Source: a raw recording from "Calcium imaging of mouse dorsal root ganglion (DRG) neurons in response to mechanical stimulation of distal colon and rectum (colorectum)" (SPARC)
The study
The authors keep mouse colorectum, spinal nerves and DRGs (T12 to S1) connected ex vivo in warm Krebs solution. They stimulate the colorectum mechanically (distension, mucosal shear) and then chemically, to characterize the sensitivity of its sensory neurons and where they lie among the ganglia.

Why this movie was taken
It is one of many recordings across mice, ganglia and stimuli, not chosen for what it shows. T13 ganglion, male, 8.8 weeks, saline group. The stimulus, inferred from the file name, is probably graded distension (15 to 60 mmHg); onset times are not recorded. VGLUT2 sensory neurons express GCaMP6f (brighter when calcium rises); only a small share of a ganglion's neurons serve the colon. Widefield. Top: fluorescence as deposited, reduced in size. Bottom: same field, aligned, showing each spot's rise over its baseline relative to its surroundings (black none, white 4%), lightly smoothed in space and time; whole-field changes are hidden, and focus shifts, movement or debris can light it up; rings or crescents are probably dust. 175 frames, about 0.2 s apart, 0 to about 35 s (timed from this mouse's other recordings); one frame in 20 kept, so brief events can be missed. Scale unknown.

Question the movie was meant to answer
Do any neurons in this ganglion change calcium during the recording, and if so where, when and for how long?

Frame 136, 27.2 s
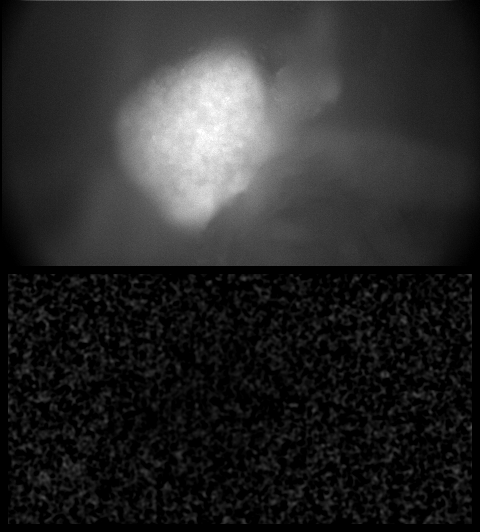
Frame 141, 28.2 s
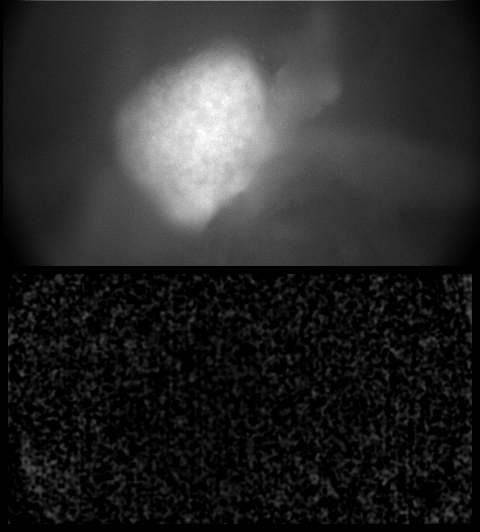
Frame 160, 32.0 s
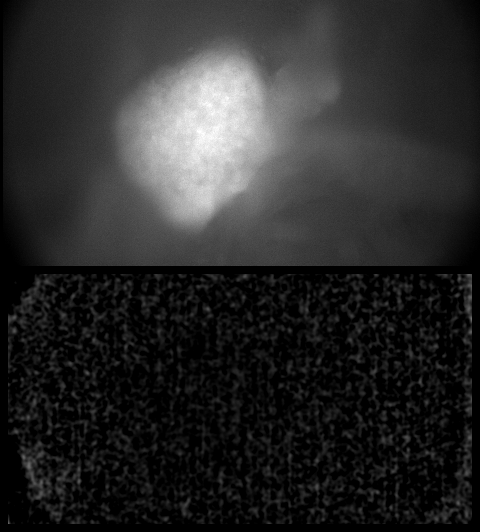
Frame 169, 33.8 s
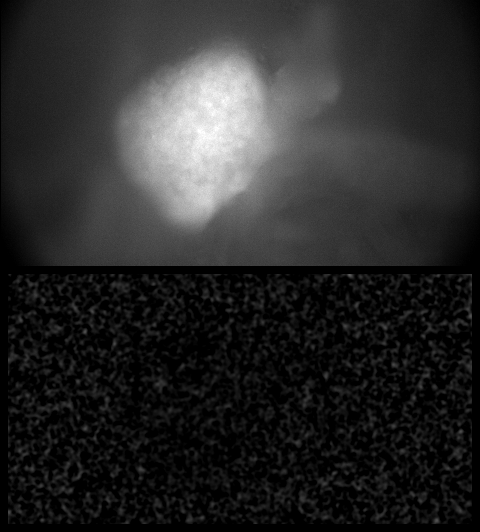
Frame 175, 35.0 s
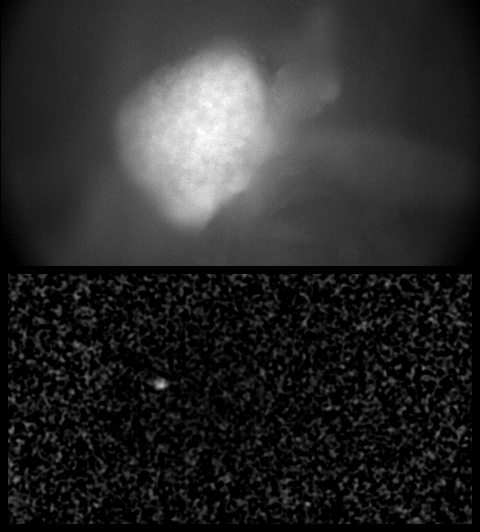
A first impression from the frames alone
A previously silent neuron switches on just as the tissue returns from a displaced position. The spot is faint at 33.8 s, clear at 34.0 s, and near 3% by 35.0 s. The edge haze and the dark corner of the map, which mark a shift of the tissue relative to the illumination, are present at 33.0 s and gone by 33.8 s, so displacement reversal and onset fall within a fraction of a second of each other. The colon and nerve are still attached, so the ganglion shift could be a tug from a pressure change, which would make this an off-response or a response to a new step. The shift could also have helped create the first faint rise. The later step at about 34.6 s, with quiet neighbours and no renewed haze, favours real calcium. The link to pressure is a guess.

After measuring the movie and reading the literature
Gut-linked neuron lights up just after tissue springs back
One sensory neuron in a mouse ganglion brightens a fraction of a second after the tissue springs back, but it does so after only 1 of 5 spring-backs and also fires in recordings where nothing jumped, so the timing may well be coincidence.

What cannot be tested comes first: there is no pressure or valve record, only one frame in 20 survives, and the movie ends while the neuron is still brightening. Any link to release of the colon is therefore inference.

The neuron itself is real. In the deposited fluorescence a soma-sized patch rises above its surroundings at frame 170 and again at 173, reaching about 2.4%, with noise of 0.26%. Black padding and vignette position give the tissue displacement, because the file was stabilised before deposit. The large return is over at frame 169 and no second shift accompanies the later step. Across this return 323 other spots changed by at most 0.75%; the cell changed by 1.92%. Processing did not create it: the measurement uses neither the map, nor its smoothing, nor my registration. Two processing limits remain. The map's temporal smoothing explains the faint glow at 169, and thinning to one frame in 20 limits the lead to about 0.2 s. A shared brightening does accompany the return, about 0.4% in the ganglion and 0.9% around the cell, so the first unreferenced brightening is partly movement or illumination. The growing local excess is not.

Is it a response to release? This cell followed 1 of 5 returns. It ignored two earlier returns here and both in the sister distension movie, including the last one, though that was smaller and only about 10 frames follow. It is not a silent neuron: it fired in 2 of 2 mucosal-flow recordings, where the tissue made no steps. Across the four cells followed, 1 of 6 onsets lay within two frames of a return. For the main movie, chance alone gives such a coincidence about one time in five, which neither proves nor excludes a link. One measurement points the other way: another cell in the sister movie starts five frames after a return, although it starts far from any detected return here.

The displacement grows from step to step and ends every 42-43 frames, which suggests programmed pressure steps with the strongest released at frame 169. The published 5-s steps do not match the stated timing exactly.

I therefore favour ordinary intermittent activity of an afferent neuron, with accidental timing (about 65%). A true off-response, possibly through fluid sweeping the mucosa, stays at about 17%. The nearest paper opened, PMC6513768, reports the same kind and size of signal from hundreds of colorectal neurons. The source paper classifies cells by distension and flow and reports the tissue movement, but says nothing of release in the text read. What is left as new is one unrepeated coincidence in one cell.

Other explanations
1. Off-response to release of the strongest step (about 18%). For: onset one kept frame after the largest return (1 of 1 at that size, 3.7 px). Against: 1 of 5 returns overall; no response after the corresponding return in lyr1_1 (frames 166-175 mean 0.05%, pre-return SD 0.20%), although the cell was visible at 3.9% in the lyr1 shear movie. That return was smaller (2.9 px) and only about 10 frames follow it. Release itself is inferred; untested.

2. Delayed response to the step, or to luminal fluid moving at release (about 10%). For: active in 2 of 2 flow movies. Against: silent at the other four returns; no flow record. Overlaps rival 1.

3. Movement, focus or illumination change alone (under 4%). For: shared brightening of 0.4% (ganglion) and 0.9% (surround) at frame 169. Against: local excess grows afterwards to 4.6% in the central 3-px radius, while the surround stays at 0.6-1.2%; second step without shift; the return at 126 gave 0.16%; same soma active in still movies.

4. Direct mechanical pull on soma or nerve (about 3%). Against: 4 of 5 returns without response.

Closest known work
Nearest: PMC6513768, opened (Methods, Results, part of Discussion). Same group and GCaMP6f line; 791 lumbosacral colorectal neurons, distension and shear, four classes including cells responding to both; transients usually over 3%. Same kind and size of signal. Differs: L5-S1 ganglia, no release timing in the parts read. Its Krebs contained nifedipine; the solution listed in PMC7991386 does not, so colon contractions may persist (inference).

PMC7991386, opened: the source study; T12-S1, same stimuli and motion correction; no release-timed firing in the text read.

PMC6288476, passages: colon afferent classes, including contraction-sensitive and rapidly adapting ones; no off-response in the passages.

PMC3791392, passages: ongoing calcium transients in afferent endings of stretched mouse colon; endings, not somata.

PMC11017743, not opened (abstract only): spontaneous calcium transients in L4 DRG.

Left as new: only one event in one T13 neuron close to a tissue return, not a demonstrated response.

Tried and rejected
Phase-correlation gave only residual jitter of up to 0.5 px because the deposited file is stabilised; replaced by padding and vignette position. The two other-mouse distension movies gave no usable displacement returns. A count of onsets near returns with hand-entered onsets gave 1 of 4 (main) and 0 of 7 (lyr1_1). An objective onset rule gave 4 onsets in main (37, 50, 70, 170) and 2 in lyr1_1 (102, 128) for the four cells; within 2 frames of a return: 1 of 6. Late clusters of spots in the shear movies looked like focus or edge changes and were not counted. A keyword look in PMC6513768 returned no match, so it was read by offset instead.

